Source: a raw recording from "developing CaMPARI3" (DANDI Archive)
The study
CaMPARI is a fluorescent calcium sensor that violet light converts permanently from green to red while calcium is high. Its fluorescence also dims reversibly on binding calcium, the opposite sign to GCaMP. To develop CaMPARI3, the authors expressed CaMPARI1 and candidate variants in mice with viral vectors and compared them by two-photon imaging.

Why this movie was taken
It is one of many recordings collected for that comparison. Primary visual cortex of a living mouse (AAV CaMPARI 1 C10), CaMPARI1 from local AAV injection, 140 µm deep by the recording's name, 950 nm excitation, recorded after photoconversion. Whether stimuli were shown is not stated. Left: fluorescence (active neurons get darker). Right: same area, fall below each pixel's 85th percentile in this clip, in noise units, white for dimming. Raw rate 30 frames per second; 8 frames averaged per movie frame (about 0.27 s), 150 frames, 0 to 39.73 s, a non-random excerpt of a longer recording. Smoothed in time (0.40 s) and space; central crop; fixed contrast; no motion or bleaching correction. Flickering mottle is noise; tissue movement, bleaching, stray light or vessel shadows can also show on the right. Scale not recorded; the picture may be rotated or mirrored.

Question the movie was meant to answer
Does the sensor's fluorescence change over time in this field, and if so where, when and for how long?

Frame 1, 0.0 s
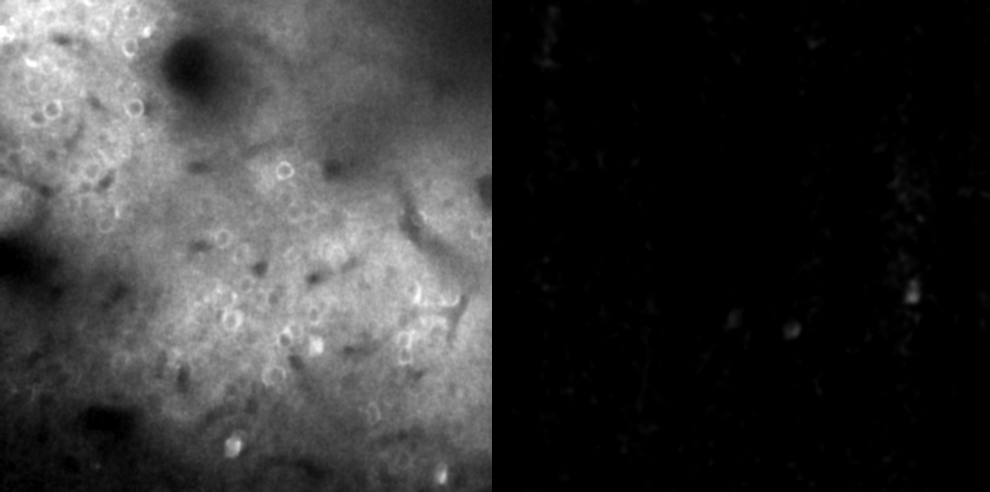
The sensor fills the cytoplasm of neurons in upper cortex, at a depth that in mouse V1 usually corresponds to superficial layer 2/3. Many somata appear as rings because the nucleus holds little CaMPARI1, while dendrites and axons packed between them give the diffuse neuropil glow. A few cells are filled throughout, probably from heavy expression or loss of nuclear exclusion. Blood vessels contain no sensor and appear as dark gaps, and the larger ones overhead probably also shade the tissue below.

When a neuron fires, calcium enters through voltage-gated channels and binds the sensor's calmodulin domain, dimming the fluorescence until pumps and exchangers clear the calcium. Earlier violet conversion is permanent; this clip tests only the reversible dimming.

At the start most somata are near their own bright level, consistent with low calcium. Three compact spots are already below theirs: the strongest lies by a bright process or soma edge near the vessel at one side of the field, and two weaker ones lie at or beside ring-shaped somata in the central cluster. These may be active neurons, but one frame cannot exclude movement or later brightening. The faint straight band through the strongest spot crosses neuropil and vessel alike, so it is probably not cellular.

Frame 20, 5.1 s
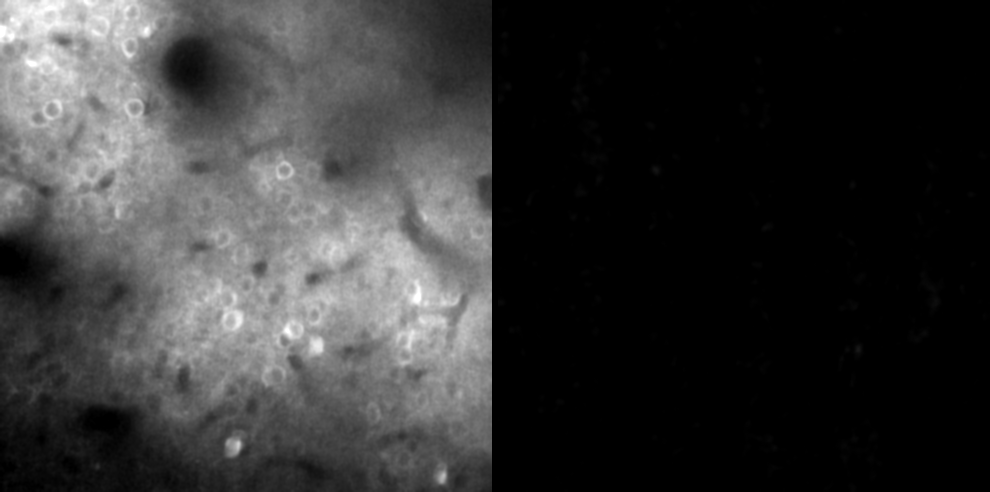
The neurons that were dim at the start regain most of their brightness within about two seconds, as expected if calcium is pumped out and released from the sensor. The clearest case is a ring-shaped soma in the central cluster, beside a bright filled cell: it begins about 8% below its later level, is within about 1% of it by 2 s, and its cytoplasmic rim goes on brightening slowly to 5.1 s. Its weaker neighbour recovers over the same period, with a slight relapse near 3 s, and the spot by the vessel is gone from about 1.6 s. Their onsets precede the clip, so the full durations are unknown.

Recovery in these somata, without matching change in most others, supports activity there. The spot by the vessel is less certain, because the vessel and nearby bright process also change slightly in appearance, suggesting a small tissue or focus shift.

Two fainter dimmings, at the field edge (0.8 to 1.6 s) and in another soma cluster (about 3.5 s), are brief and ambiguous. By 5.1 s no compact dimming stands out, so most somata are probably at low calcium.

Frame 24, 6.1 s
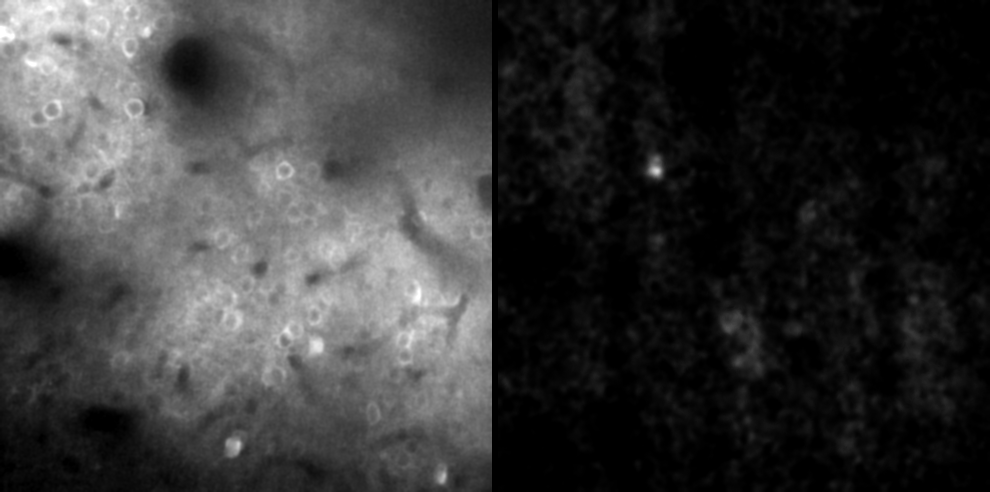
Neuropil across the whole field and several somata dim together within about a second, the neuropil by roughly 3%, probably because dendrites and axons share a rise in calcium. In mouse V1, neuropil calcium responds reliably to gratings and fluctuates coherently over at least 200 µm (PMC5519560). Five other recordings of this dataset show field-wide dimming about every 12 s, at the same phase from the start of recording as here, so a timed visual stimulus is the likeliest driver, though none is documented.

The strongest response is a compact double spot beside a small vessel. It is already faint at 5.1 s, grows steadily to 6.1 s and has no obvious ring soma, so it may come from a weakly labelled cell or neurites.

In the central cluster, the larger ring-shaped soma loses much of its rim signal, and the ring soma beside the filled cell starts to dim too, more faintly. By position these are the two cells that were dim at the start. A filled cell away from the cluster dims less than the neuropil around it, which argues against a simple loss of excitation light. Sideways tissue displacement is far smaller than a soma; a slight focus change remains possible. No recovery is visible yet.

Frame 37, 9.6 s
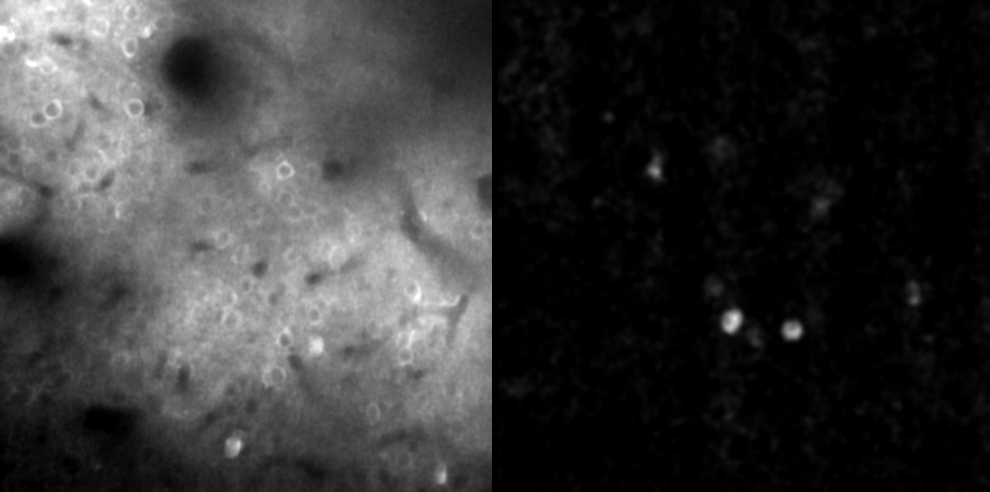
Two neurons in the central cluster enter a strong, sustained high-calcium state while the shared neuropil response starts to subside. Call the ring-shaped soma beside the bright filled cell the first neuron, and the larger ring soma a short distance away the second. Both were already faintly dim at 6.1 s and darken steeply and almost in step, the second leading by at most a few tenths of a second. Both stay dim through 9.1 s, when they are nearly a fifth darker than their surroundings allow, and ease only slightly by 9.6 s. This probably reflects repeated firing, with slow calcium release from the sensor smoothing it. Their near-synchrony suggests common input, though it does not show that they are connected.

The dimming fills each soma outline, with a weaker centre in the first matching its sensor-poor nucleus. An adjoining ring soma and the filled cell keep their brightness. This selectivity makes activity much likelier than a focus shift.

The double spot beside the small vessel peaks around 6.7 s, about 17% down, and then fades slowly. Weaker, slower dimming at three other sites, including the one by the bright process, may be less active cells or neurites.

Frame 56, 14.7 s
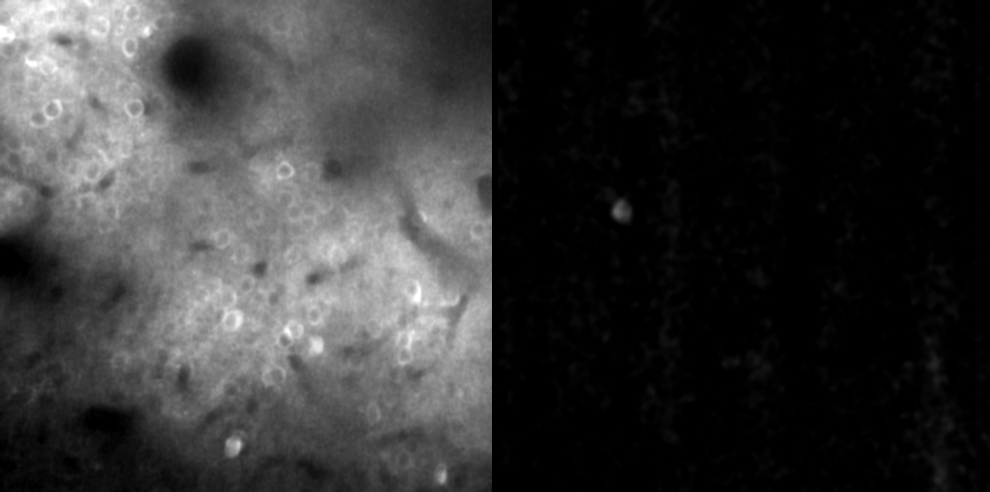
The two active neurons in the central cluster return to low calcium, and the field goes quiet before a different neuron starts to respond. Their dimming has fallen by half by about 10.4 s in the second neuron and 11.2 s in the first, and looks faint by then. The first neuron is nearly back by 12.3 s, and the second, with a trace left then, by about 13.1 s. This gradual return over about three seconds probably combines calcium extrusion with slow release from the sensor, after firing has declined or stopped. Both cytoplasmic rims reappear brightly in place while neighbouring somata barely change, further supporting calcium activity over a focus shift.

The double spot beside the small vessel, the weaker sites and the neuropil recover over the same period, consistent with the end of a shared episode of input.

By 14.7 s a compact, soma-sized dimming appears well away from the central pair, absent at 13.9 s. It is probably a newly firing neuron, since the pair stays bright, but its duration is still unknown. The faint straight bands cross many structures and are probably not cellular.

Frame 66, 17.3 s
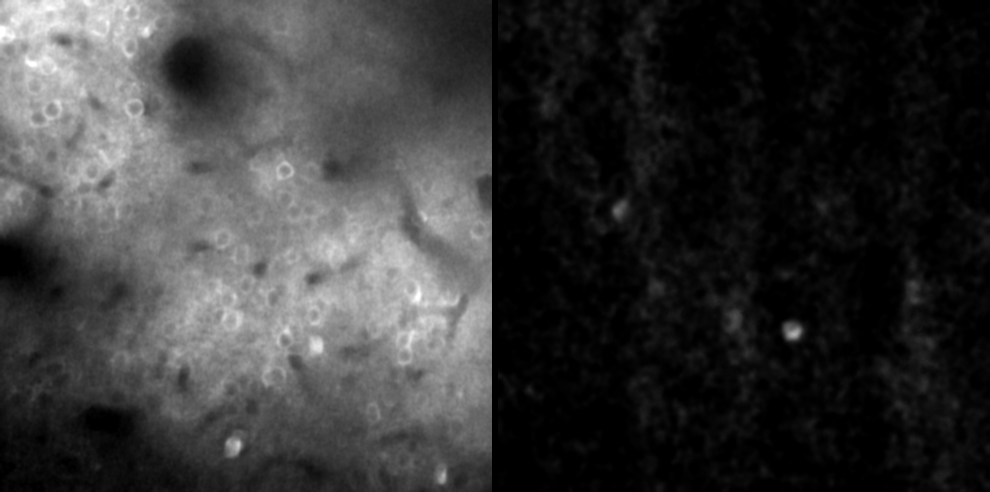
One neuron completes much of a calcium transient while another, in the central cluster, moves into a high-calcium state. The new responder from 14.7 s dims steeply by 15.2 s, reaches its maximum, about a fifth down, at 15.5 s, then recovers gradually: half is back by about 16.8 s and somewhat under half remains at 17.3 s. This fast onset and slower return fit a short burst of firing followed by calcium clearance and release from the sensor. Its soma stands out little from the neuropil, so even a weakly labelled cell can report activity. Neuropil is not falling sharply when it starts, so it responds on its own schedule.

The central neuron is faintly dim by 15.5 s and deepens steadily to 17.3 s, when its bright rim has largely disappeared. It is by position the first neuron of the earlier active pair, responding again after about three quiet seconds. Its adjoining ring soma and filled neighbour remain visible in place, arguing against a focus shift. Its slower rise suggests firing that builds up. At 17.3 s the second neuron is starting faintly, along with patchy neuropil dimming.

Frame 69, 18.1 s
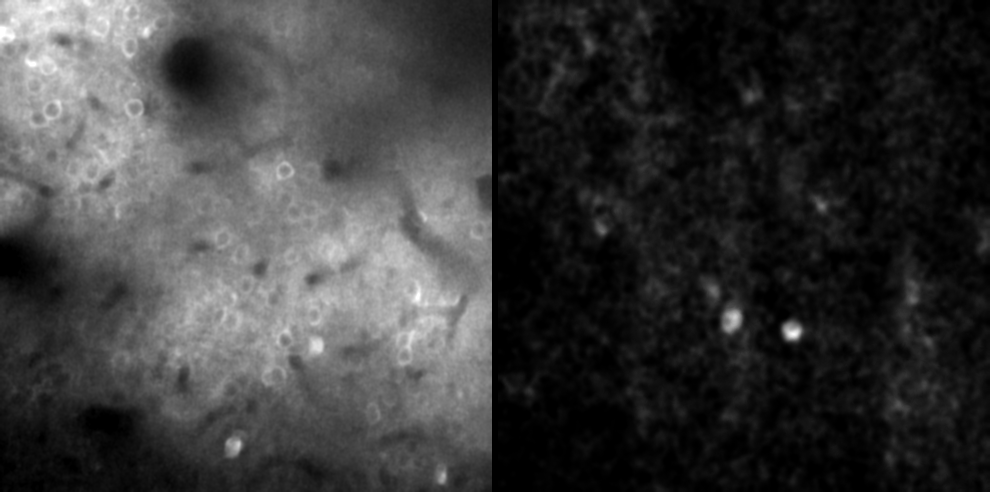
The second neuron of the central pair now joins the first in a high-calcium state, so the pair is active together again, as in the earlier episode. The faint start at 17.3 s was real: its dimming grows in every frame and fills the soma outline by 17.9 to 18.1 s, slightly weaker in the sensor-poor nuclear centre, while its bright cytoplasmic rim is largely lost. The first neuron was already strongly dim and deepens further, so the onsets are separated by more than before, by about a second and a half. Recurring shared input is the likely explanation for the overlap, but the first neuron started before it.

That input shows in the neuropil, which dims across the whole field from about 17 s, twelve seconds after its earlier fall. The interval matches the cycle seen in other recordings of this dataset and supports a timed stimulus.

A weaker dimming builds beside the second neuron, and another away from the cluster; both could be less active cells or neurites. The earlier responder keeps fading, but a separate soma-sized spot appears next to it. Other ring somata hold their positions, arguing against a large focus shift.

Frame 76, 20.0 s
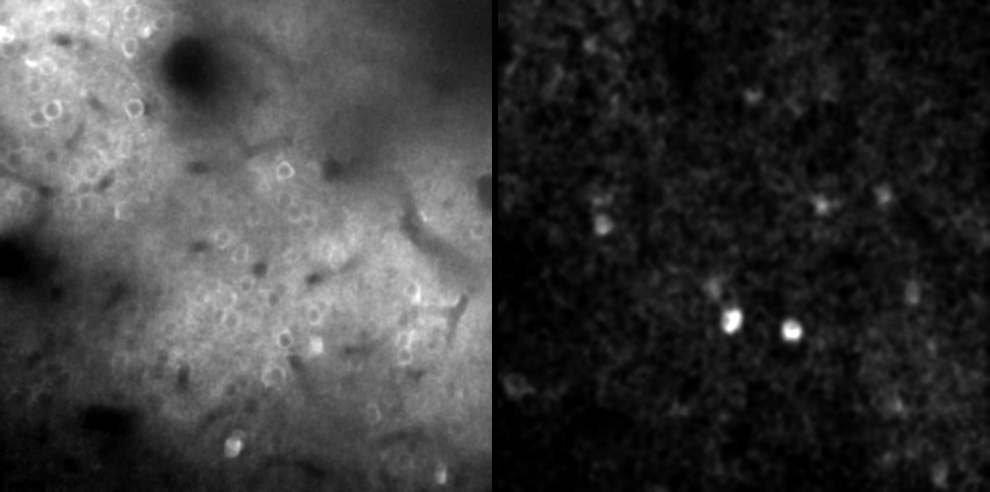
The central pair hold a sustained high-calcium state, and the second neuron catches up with the first. Its dimming deepens until about 19.2 to 19.5 s, and its weaker nuclear centre largely fills in. Both cells then stay near maximal, each about a quarter below its bright level, and neither shows clear recovery by 20.0 s. Continued firing probably sustains this second episode, now nearly five seconds old in the first neuron.

The field-wide neuropil dimming persists and deepens slightly, to between 4 and 5% below its bright level, so broad input continues alongside the selective somatic response.

Several weaker sites respond more selectively. The soma-sized spot that appeared beside the earlier responder is now about 11% down and near its peak, probably another active neuron. A site beside the branching vessel emerges by 19.2 s and strengthens, while another between it and the central pair, which also dimmed in the first episode, grows slowly; both are probably weakly labelled cells or neurites. The spot by the bright process dims with the pair again, but the adjacent small vessel changes appearance, so local movement may contribute there.

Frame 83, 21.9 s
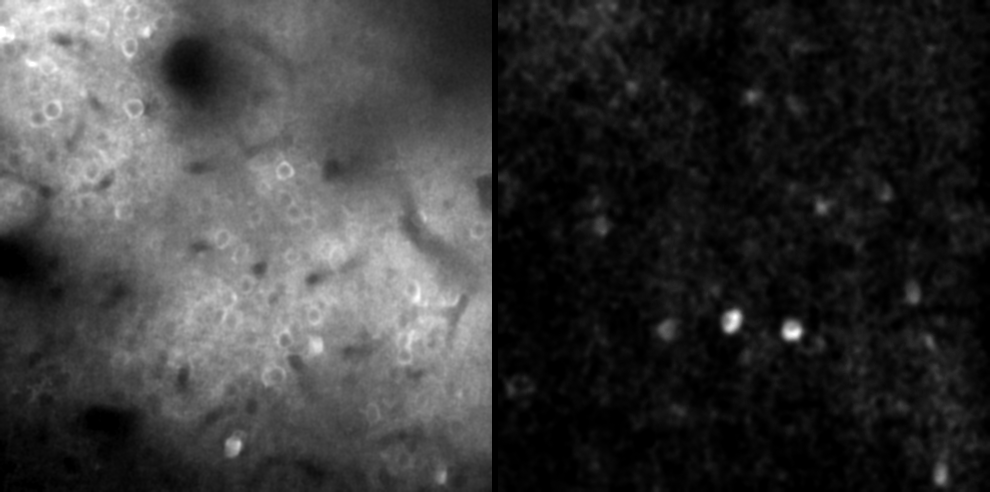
The central pair begin to leave their high-calcium state just as a third neuron in their cluster responds. Both cells stay strongly dim through 21.3 s, then ease slightly by 21.9 s. Firing has probably slowed, but calcium clearance is only starting, nearly seven seconds into the first neuron's episode and about five into the second's. The third neuron lies on the far side of the second from the first. It shows no clear dimming at 20.5 s, a soma-sized patch by 21.3 s and its greatest dimming, about 8%, near 21.6 s. It is far weaker than the pair, so it probably fires less or later under the same input.

The neuropil stays dim until about 21 s and then starts to brighten across the field, together with the pair, so the shared input seems to end here. The patch beside the second neuron, the site by the branching vessel and the double spot beside the earlier responder fade as well. A brightly filled cell at the field edge dims further to about 21.6 s. This may be calcium, but in so bright a cell a slight shift could look similar.

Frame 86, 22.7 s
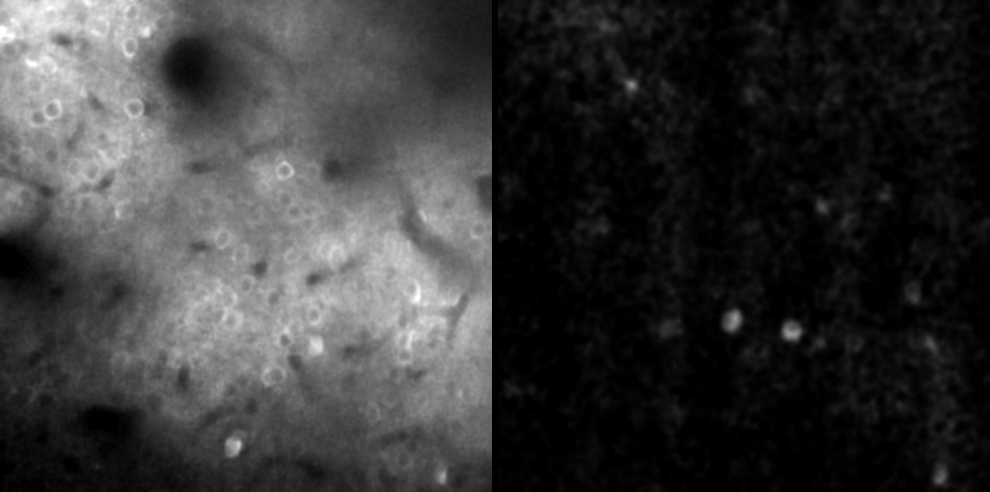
The central pair now clear calcium together. Their dimming weakens in every frame from 21.9 to 22.7 s, at a similar rate in both cells, and is near half its peak by the end, about one and a half seconds after the decline began. The first neuron recovers faster in its sensor-poor nuclear centre, leaving a ring of residual dimming where the cytoplasm holds most sensor. The parallel decline suggests that their shared input has dropped, with clearance and release from the sensor probably setting the pace, as after the first episode.

The third neuron falls to about half its small peak without strengthening beyond 21.6 s, so its response was weak and brief, probably only a few spikes. The filled cell at the field edge eases more slowly, and most weaker sites fade. Background neuropil brightens by about 2% over the same second or so, so part of these fainter recoveries is shared by the whole field.

One spot smaller than a soma, near a bright ring soma by the large round vessel shadow, strengthens instead. It may be an active neurite, but local movement is possible.

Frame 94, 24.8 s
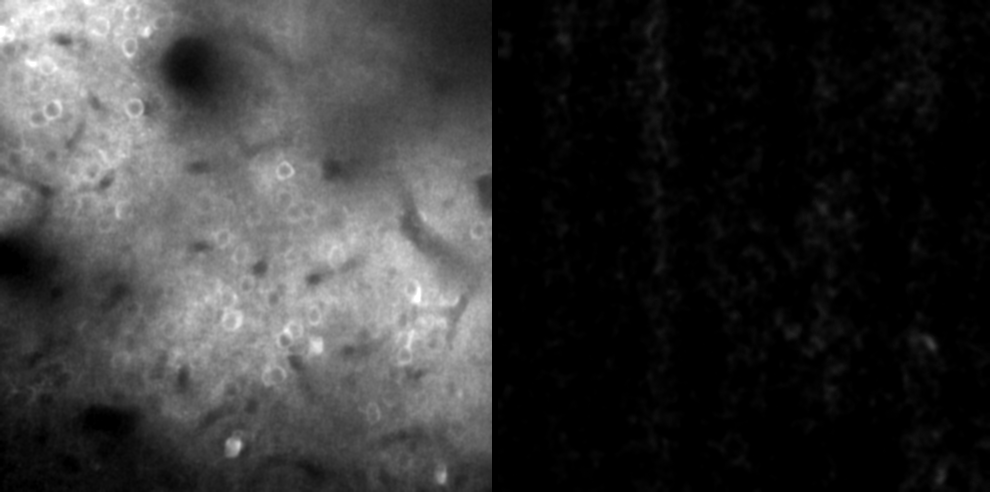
The central pair finish clearing most of their calcium, ending their second shared episode. Most of the remaining dimming disappears between 22.9 and 23.7 s, followed by a slower tail: the second neuron is barely detectable by 24.0 s and nearly gone by 24.5 s, while the first keeps a faint trace at 24.8 s, about a fifth of its peak. Both cytoplasmic rims are bright again in place. Recovery again takes about three seconds, as expected if clearance and sensor release set the pace once firing stops. After the first episode, however, the second neuron kept the last trace. This reversal suggests that when each cell stopped firing also matters, rather than a fixed difference in clearance.

The third neuron and most weaker sites fade too. The small spot near the large vessel shadow is nearly gone by 24.0 s, so its strengthening was brief. Neuropil brightens as well, completing its own second cycle of dimming and return. A faint spot by the bright process persists, possibly from local movement.

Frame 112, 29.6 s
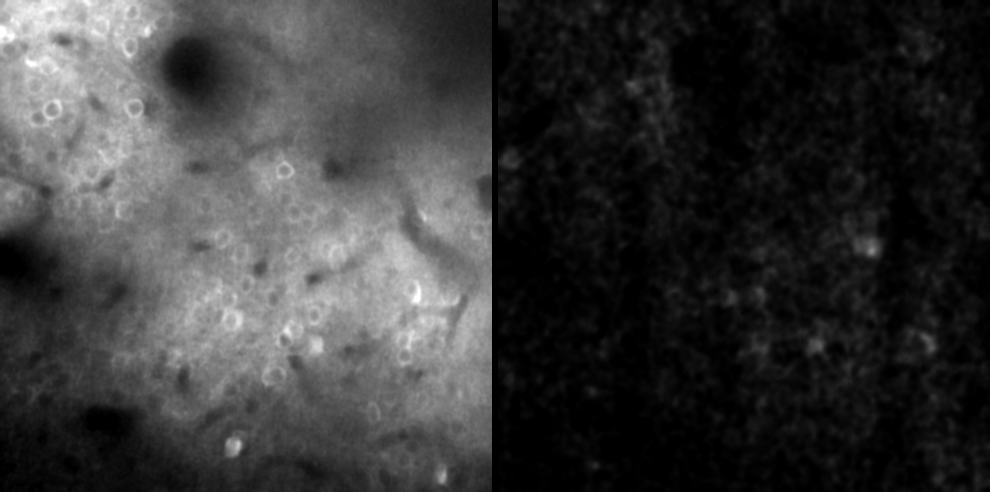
A different neuron produces a brief calcium transient while the central pair stay quiet. In the soma-rich tissue away from the central cluster, a compact soma-sized dimming is faint at 26.4 s, clear at 27.2 to 28.0 s, when it reaches about 10%, weaker by 28.8 s and nearly gone by 29.6 s. It lies at or very near the site that dimmed briefly around 3.5 s, so the same cell may have fired twice. This probably reflects short bursts of firing, too brief to prolong the high-calcium state, and it comes while the neuropil is bright.

The bright filled cell beside the pair dims weakly from 25.6 s and more clearly by 28.0 s, then holds. It may be firing modestly, though bleaching or a slight shift could look similar in so bright a cell.

From about 29 s neuropil dims broadly, with compact spots near the branching vessel and in the central cluster. This third field-wide fall comes about twelve seconds after the second, as the second came after the first. So regular a return is better explained by timed shared input than by chance movement, although the spot by the branching vessel could still include a local shift. The persistent arc by the bright process is probably movement.

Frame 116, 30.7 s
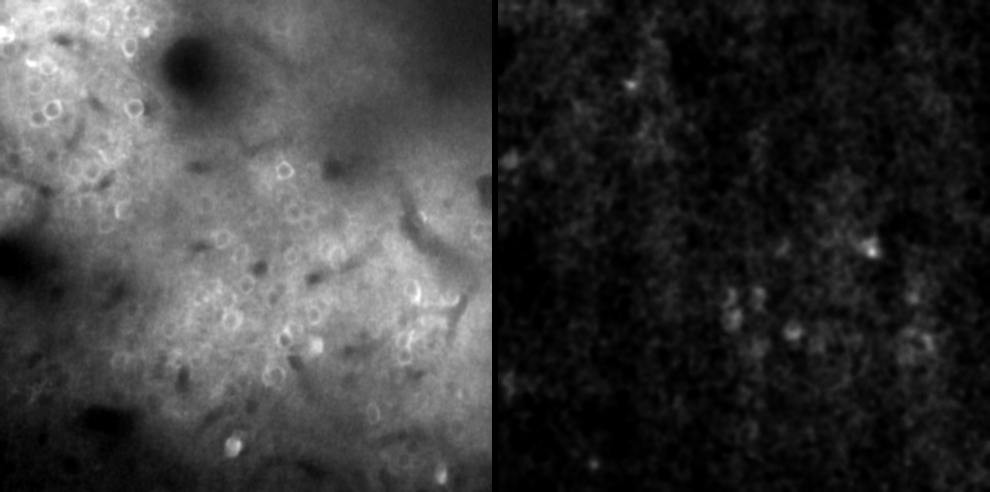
The central pair start a third shared episode after four to five quiet seconds. By position, these are the same two ring-shaped somata. The first, beside the filled cell, begins to dim between 29.3 and 29.9 s and is clearly dim by 30.7 s. The second dims alongside it, slightly later and a little more weakly, as a ring with a paler centre, as expected where cytoplasm holds most of the sensor. This time both onsets follow the field-wide neuropil fall within about a second, as in the first episode. Repeated co-activation strengthens the case for common input, though not for a direct connection.

Two compact sites beside the second neuron dim slightly earlier and then level off, so they may be neighbouring cells or neurites sharing this input. The filled cell recovers while the pair dims. This reversal argues against steady bleaching as its only cause and against one uniform focus shift.

The spot by the branching vessel strengthens to about 30.1 s, roughly 11% down, and holds. Activity is possible, but movement remains plausible there. The small site near the large vessel shadow dims again, probably an active neurite or a local shift.

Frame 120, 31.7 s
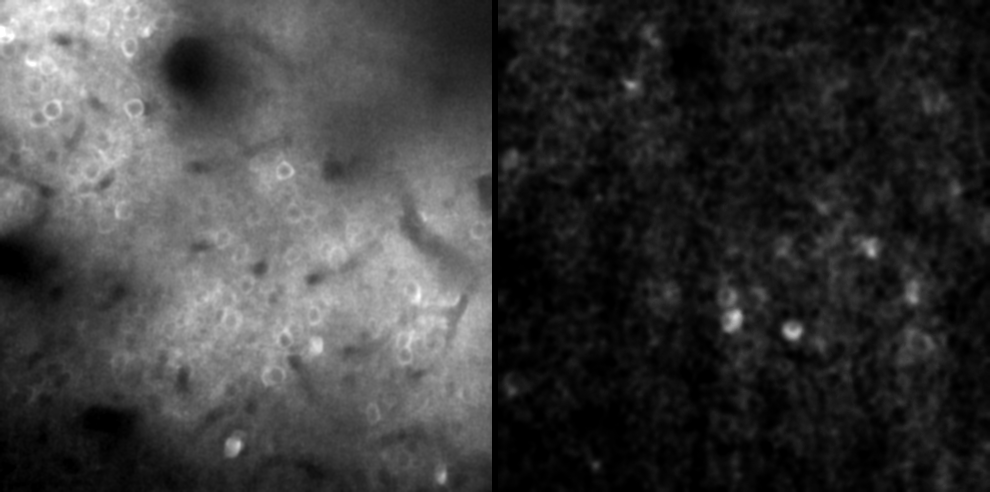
The central pair move further into their third shared high-calcium state. Dimming deepens in both cells from 30.7 to 31.7 s, most clearly by 31.2 s, and the second neuron catches up with the first as its bright cytoplasmic rim is largely lost. The first stays weaker toward its centre, as expected of a sensor-poor nucleus. Continued firing is probably adding calcium faster than the cells can clear it, and no recovery is visible.

The two sites beside the second neuron now diverge. One persists and resolves into a faint ring, so it is probably a neighbouring soma rather than neurites, while the other fades. The filled cell beside the first neuron stays bright, so the response remains selective.

The spot by the branching vessel weakens slightly. The site on the bright process strengthens and elongates, but the small vessel beside it becomes more distinct at the same time, so local movement remains plausible there.

